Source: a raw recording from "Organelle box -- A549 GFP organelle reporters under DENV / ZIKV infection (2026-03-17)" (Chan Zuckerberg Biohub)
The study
Live A549 human lung adenocarcinoma cells, each well carrying one GFP-tagged organelle marker, were imaged in 3D every 6 hours on a spinning-disk confocal in two uninfected wells, one Dengue-virus well and one Zika-virus well. With this marker there are 18 uninfected, 9 Dengue and 8 Zika fields.

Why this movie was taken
It is one uninfected control field (well A1) of that collection, not chosen for what it shows. Left panel: GFP-tagged NPM1, a nucleolus marker, as a maximum projection that may not span the cells' whole depth, shown with gamma 0.7; the brightest parts can saturate. Right panel: label-free phase of the same field, one plane, reconstructed from brightfield. Five frames, at 0, 6, 12, 18 and 24 h after the first frame; in the infected wells filming began a few hours after virus was added. Scale 0.353 µm per pixel. Cells can move, divide or detach unseen between frames. Bleaching, drift and focus are not corrected. Fields of one well may overlap and are not independent replicates.

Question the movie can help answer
Without virus, what do the NPM1-GFP signal and the cells' number, shape and position look like over 24 h, as a baseline for the infected wells?

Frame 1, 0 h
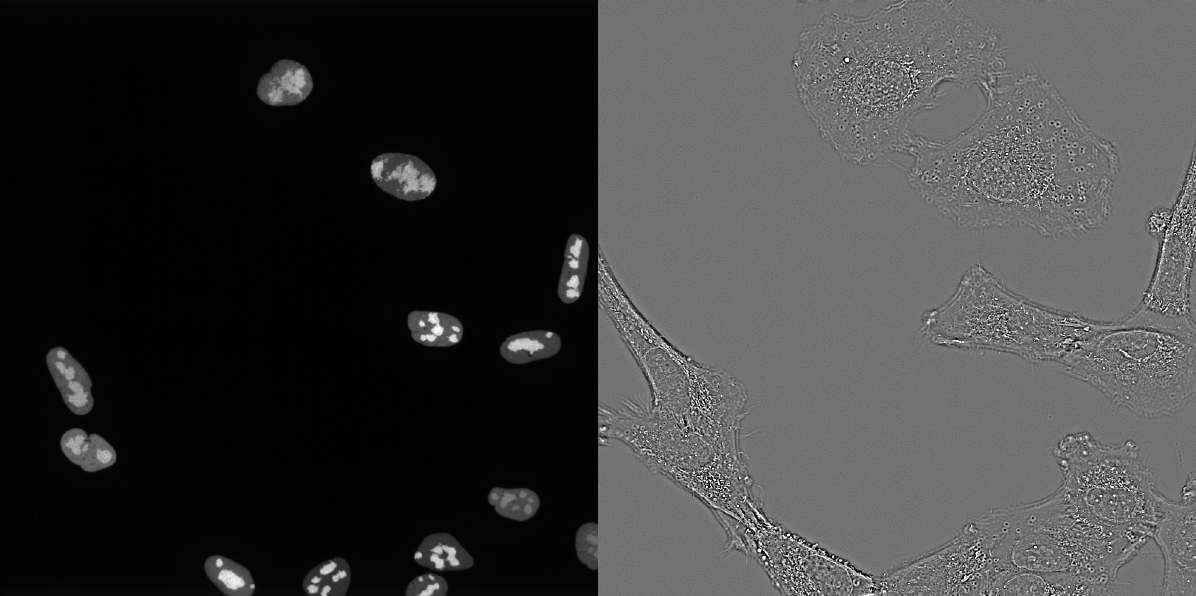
These A549 lung carcinoma cells are in interphase and appear to be making ribosomes. NPM1 is an abundant, mobile protein of the nucleolus's outer granular component, where it helps assemble ribosomal subunits. Nucleoli form around active rRNA genes, fuse and reshape like viscous droplets, and come apart at mitosis. From other work, movement of NPM1 into the nucleoplasm is a hallmark of nucleolar stress (PMC5133708). This uninfected well shows how much of that variation occurs without Dengue or Zika virus.

At the start, about 13 nuclei, some cut by the field edge, hold NPM1-GFP in dense nucleoli over a dimmer nucleoplasmic pool, with the cytoplasm essentially dark. No cell is rounded up for mitosis. Cells differ markedly: many have several compact, lobed nucleoli or one elongated body, whereas the two very flat, broadly spread cells at the top carry large, ragged nucleolar masses with less contrast against the nucleoplasm. Their great spread and large nuclei (about 230 and 290 µm²) could mean a late G2 or a polyploid or senescent-like state. A few nuclei, including a deeply notched one at the left, have nucleoli only about twice as bright as the nucleoplasm, against four- to six-fold in the sharpest. Their nucleoplasm is not dimmer, so a more even NPM1 partition, or a thicker nucleus, explains this better than low expression alone. The cells are adherent and sparse, some elongated in strands, leaving open substrate to migrate into.

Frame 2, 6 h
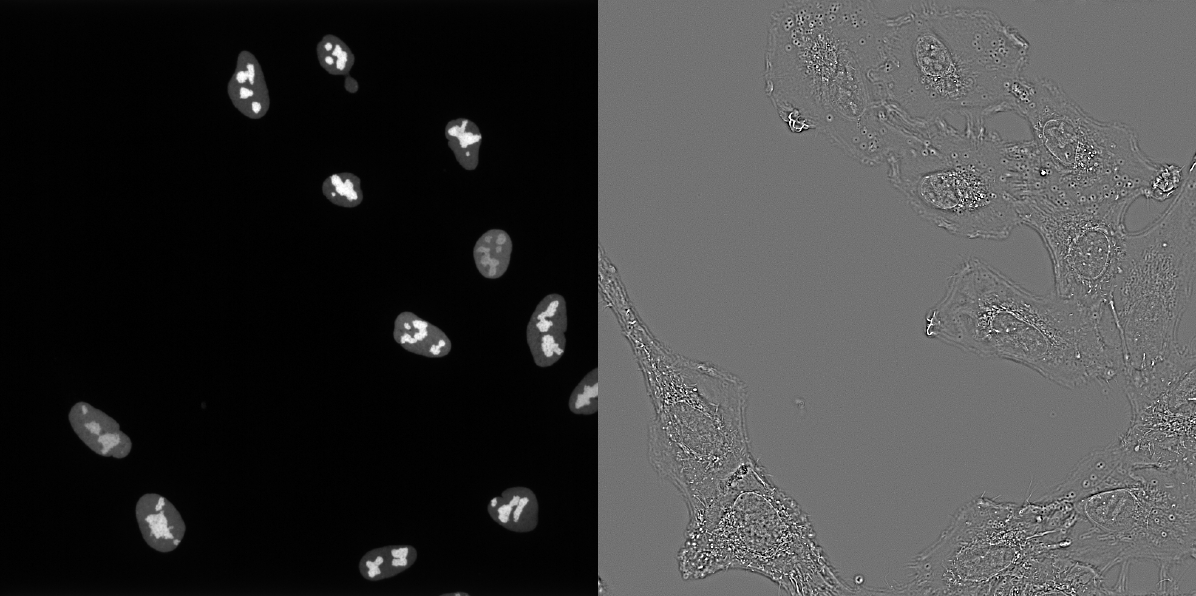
The two very flat cells at the top probably both divided between frames: four smaller cells now occupy that area, and they carry similar vesicle-rich cytoplasm. Three of their nuclei are about half the size of the parents' (roughly 120-155 µm²). The fourth, at about 220 µm², is nearly as large as a parent, so it could be one that never divided, with a neighbour having moved in; mitosis itself was not caught. If they are daughters, their parents were still cycling, which weakens my earlier senescence suggestion, and the ragged nucleoli may have belonged to a pre-mitotic state. All four now hold NPM1 in compact nucleoli about six times as bright as the nucleoplasm, against two- to three-fold in the flat cells, as expected when nucleoli reassemble and fuse after mitosis.

One of these nuclei has a small side lobe on a thin neck that contains nucleoplasmic NPM1-GFP but no nucleolus. It is probably a nuclear bleb or a micronucleus-like remnant of imperfect chromosome segregation, so such defects occur here without virus.

Elsewhere cells migrated and nucleoli reshaped, making many identities uncertain. The visible count stays near 13, implying that some cells left the field. One nucleus among bright neighbours, not traceable to the first frame, has low nucleolar contrast but a well-filled nucleoplasm.

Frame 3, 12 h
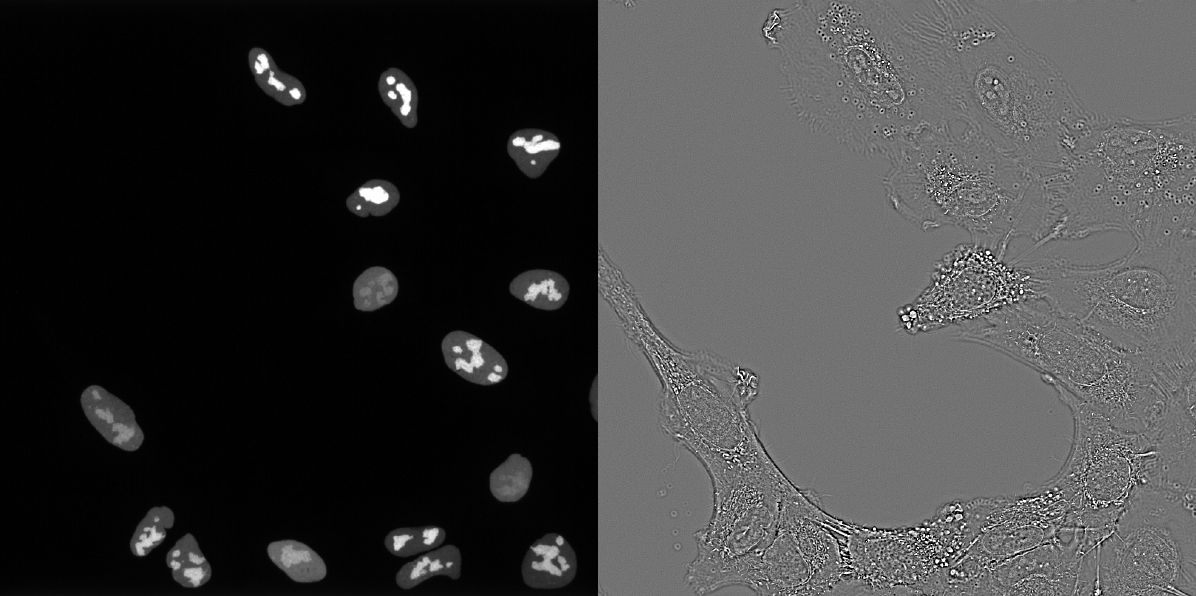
The uninfected population is growing, with about 16 nuclei in view against 13 at 6 h. Lower left, two small, closely paired nuclei now sit where one larger nucleus was, so that cell probably divided unseen. A tight pair along the bottom need not be a second division: two such nuclei lay together there at the start, and at 6 h one was in view with another just cut by the edge. Other newcomers probably migrated in.

The four upper cells can be followed. Their three small nuclei have enlarged, to about 170-210 µm², as expected in G1, supporting their origin as daughters; the large fourth one has not. Nucleolar layout largely persists in several, including a small satellite nucleolus, so reshaping in interphase is slow. The nucleus with the side lobe now tapers at that end with no separate lobe, favouring a reabsorbed bleb over a micronucleus, though the lobe may be hidden.

A nucleus of low nucleolar contrast, probably the one seen at 6 h, now lies in a contracted, granular cell at the gap's edge. Its total NPM1-GFP signal and nucleoplasmic level are almost unchanged while its nucleoli stand out even less, so NPM1 is spread more evenly rather than lost. Stress, approaching mitosis or a thicker nucleus in a contracted cell could each do this. Two more nuclei lower in the field are similarly even, one with almost no distinct nucleoli. Such low-contrast nuclei therefore occur without virus.

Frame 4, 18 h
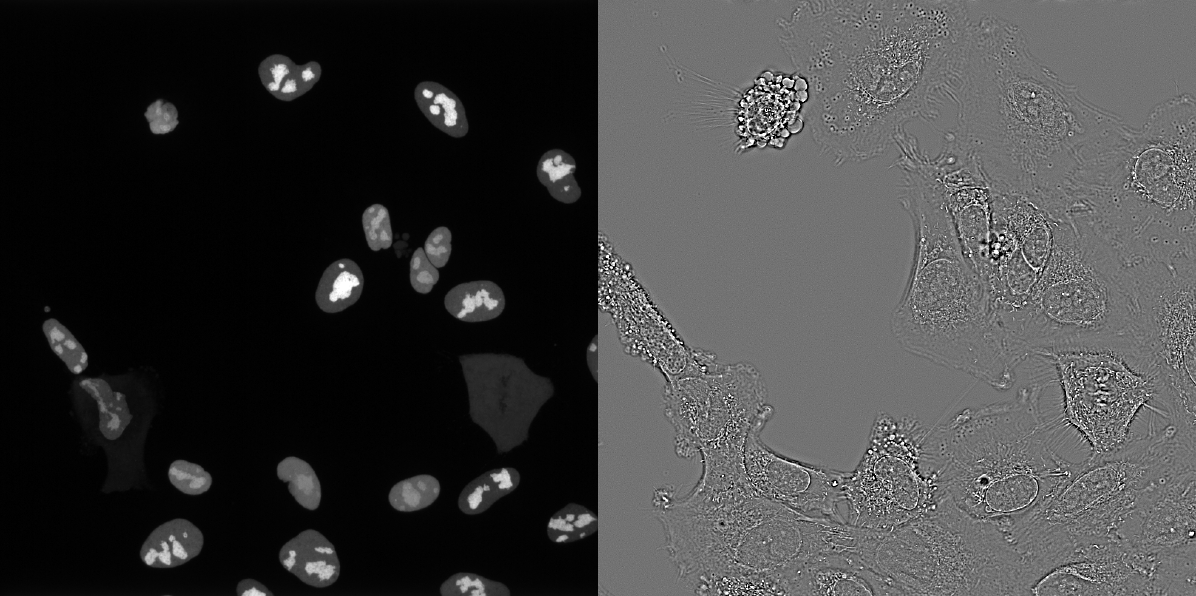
Mitosis is caught for the first time. Near the right edge, one A549 cell has NPM1-GFP spread dimly through the whole cell around dark streaks lined up across its middle, probably a metaphase plate seen edge-on, as expected once nucleoli and nuclear envelope come apart. It has contracted, leaving retraction fibres. At the left, another cell leaks some NPM1 into its cytoplasm but keeps a misshapen nucleus and nucleolus, so envelope rupture seems likelier than mitosis.

Division and migration have raised the count to about 21 nuclei, and about seven of them, against three at 12 h, now have nucleoli less than about twice as bright as a well-filled nucleoplasm. Many are small or sit in contracted cells near the gap, so recent division, thicker nuclei or mild stress are all possible. Three surround a cluster of refractile, faintly NPM1-containing fragments where the granular cell was. Two of them touch and could be its daughters, but all three together carry about twice its NPM1 signal, so it is unlikely to be the source of all. The fragments may be shed blebs or remains of a dying cell.

A rounded, heavily blebbed cell, tethered by retraction fibres, now sits in the gap. Its nucleus is compact but intact, with NPM1 still in nucleoli, so it may be dying or only contracted and blebbing. The upper nuclei largely keep their nucleolar layouts, though one is now waisted.

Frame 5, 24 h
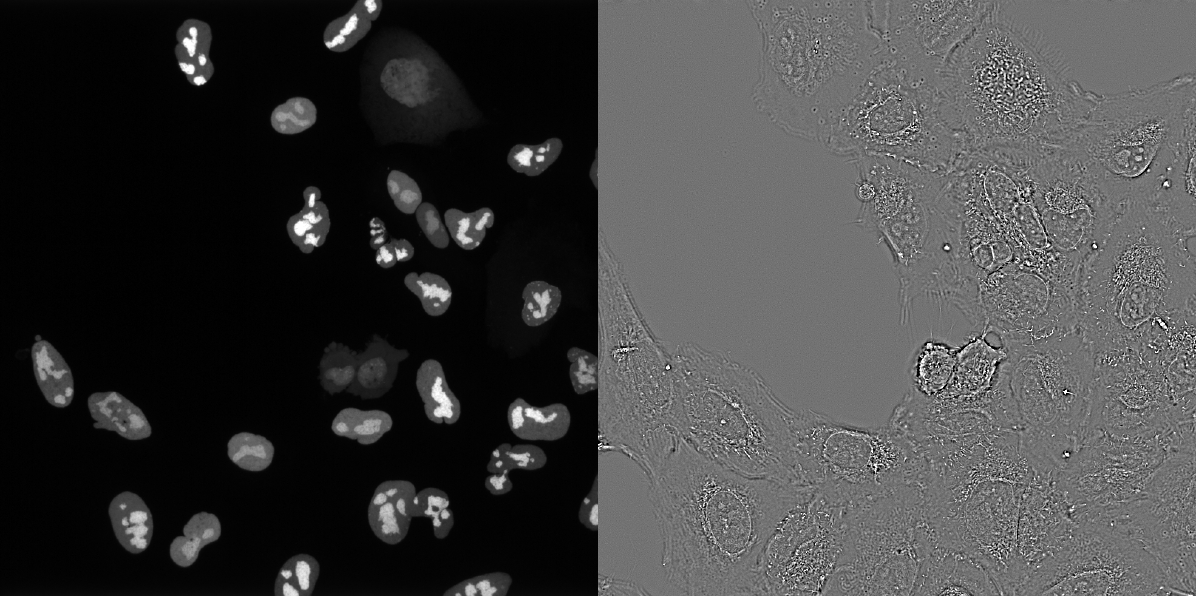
The uninfected cells keep proliferating and packing together: about 30 nuclei are in view, against about 21 at 18 h and 13 at the start, although migration across the field edge also contributes. Two touching, rounded cells at the gap's edge probably just divided. NPM1-GFP still fills their cytoplasm and is only weakly concentrated in their nuclei, fitting re-import before nucleoli rebuild; marginal blebs leave early death possible. The broad cell at the top has also lost distinct nucleoli, with NPM1 in its cytoplasm and a mottled nucleus, so it is probably entering mitosis.

The mitotic cell from 18 h cannot be traced. Nearby, a nucleus with many small NPM1 foci and faint cytoplasmic signal may be a product of it. Several other nuclei are lobed or split, including a cluster of three small ones, perhaps after faulty division.

At the left, the cytoplasmic leak is gone and the likely same nucleus remains, supporting envelope rupture and repair. The heavily blebbed cell is no longer recognisable. It may have detached, or respread, since a flat cell whose nucleus has similarly even NPM1 now lies about 50 µm from its position. Low-contrast nuclei remain common. Such variation is baseline here.

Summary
NPM1 concentrates in the granular component of nucleoli, where ribosomal subunits are assembled, and exchanges with a nucleoplasmic pool. From other work, nucleoli disassemble at mitosis and rebuild afterwards. In these uninfected A549 cells, most interphase nuclei held dense NPM1-GFP nucleoli throughout. At 0 h, two very flat cells had large, ragged, low-contrast nucleoli. By 6 h, four smaller cells with compact nucleoli occupied their area, so both probably divided unseen, although one of the four nuclei was almost parent-sized. From 6 to 12 h the three small upper nuclei enlarged, and some kept their nucleolar layout. At 18 h one cell had NPM1 throughout it around aligned dark streaks, probably a metaphase plate. Another had cytoplasmic NPM1 but retained a nucleus, and a third was rounded and blebbed with an intact nucleus, either dying or contracted. By 24 h the cells had filled much of the open substrate. Two touching, rounded cells had probably just divided, and a broad cell at the top was probably entering mitosis. Lobed and split nuclei were now common.

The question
The movie answers this partly. Without virus, NPM1-GFP stays mainly nucleolar in most cells, in compact, lobed or elongated bodies over a dimmer nucleoplasm (all frames). Every frame also has nuclei with little nucleolar contrast, about seven or eight by 18 and 24 h. Their nucleoplasm is brighter than in the other nuclei, so NPM1 is more evenly spread rather than scarce. Other uninfected fields range from none of these nuclei to about half, even within one well, so they cannot by themselves be read as a viral effect. A few cells have cytoplasmic NPM1 (18 and 24 h). Nuclei in view numbered about 13, 13, 16, 21 and 30, so the population grew through division and immigration, whose shares cannot be separated. Cells migrated into the gap, and open substrate fell from over half of the field to under a third. Six-hour gaps hide most divisions and deaths. One field, with uneven expression and uncorrected bleaching and focus, cannot set baseline rates or intensities.

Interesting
1. Mitotic-looking cells remained spread. The cell with dispersed NPM1 at 18 h was angular, and the one at 24 h was broad and flat. They may round only partly, or be caught before rounding. Mitosis is likely at 18 h, less certain at 24 h. Imaging every few minutes with a DNA dye would test this, and would keep mitotic NPM1 dispersal from being mistaken for a viral effect.

2. The left cell's cytoplasmic NPM1 at 18 h was gone by 24 h, with a likely matching nucleus still there. This could be envelope rupture and repair. I am moderately unsure, because mitotic exit or mistaken identity could also explain it. A nuclear-import reporter with labelled BAF (a protein recruited to ruptures, PMC9617480) would distinguish them.

3. Lobed, split or clustered nuclei seemed commoner by 24 h, following a notched nucleus at 0 h and a side-lobed one at 6 h. Another uninfected field of this well has lobed nuclei from the start. Faulty division, crowding, NPM1-GFP expression or light damage could contribute. The shapes are clear, but the cause is not. Lineage tracking with labelled histone and lamin, compared against untagged and unilluminated cells, would help.

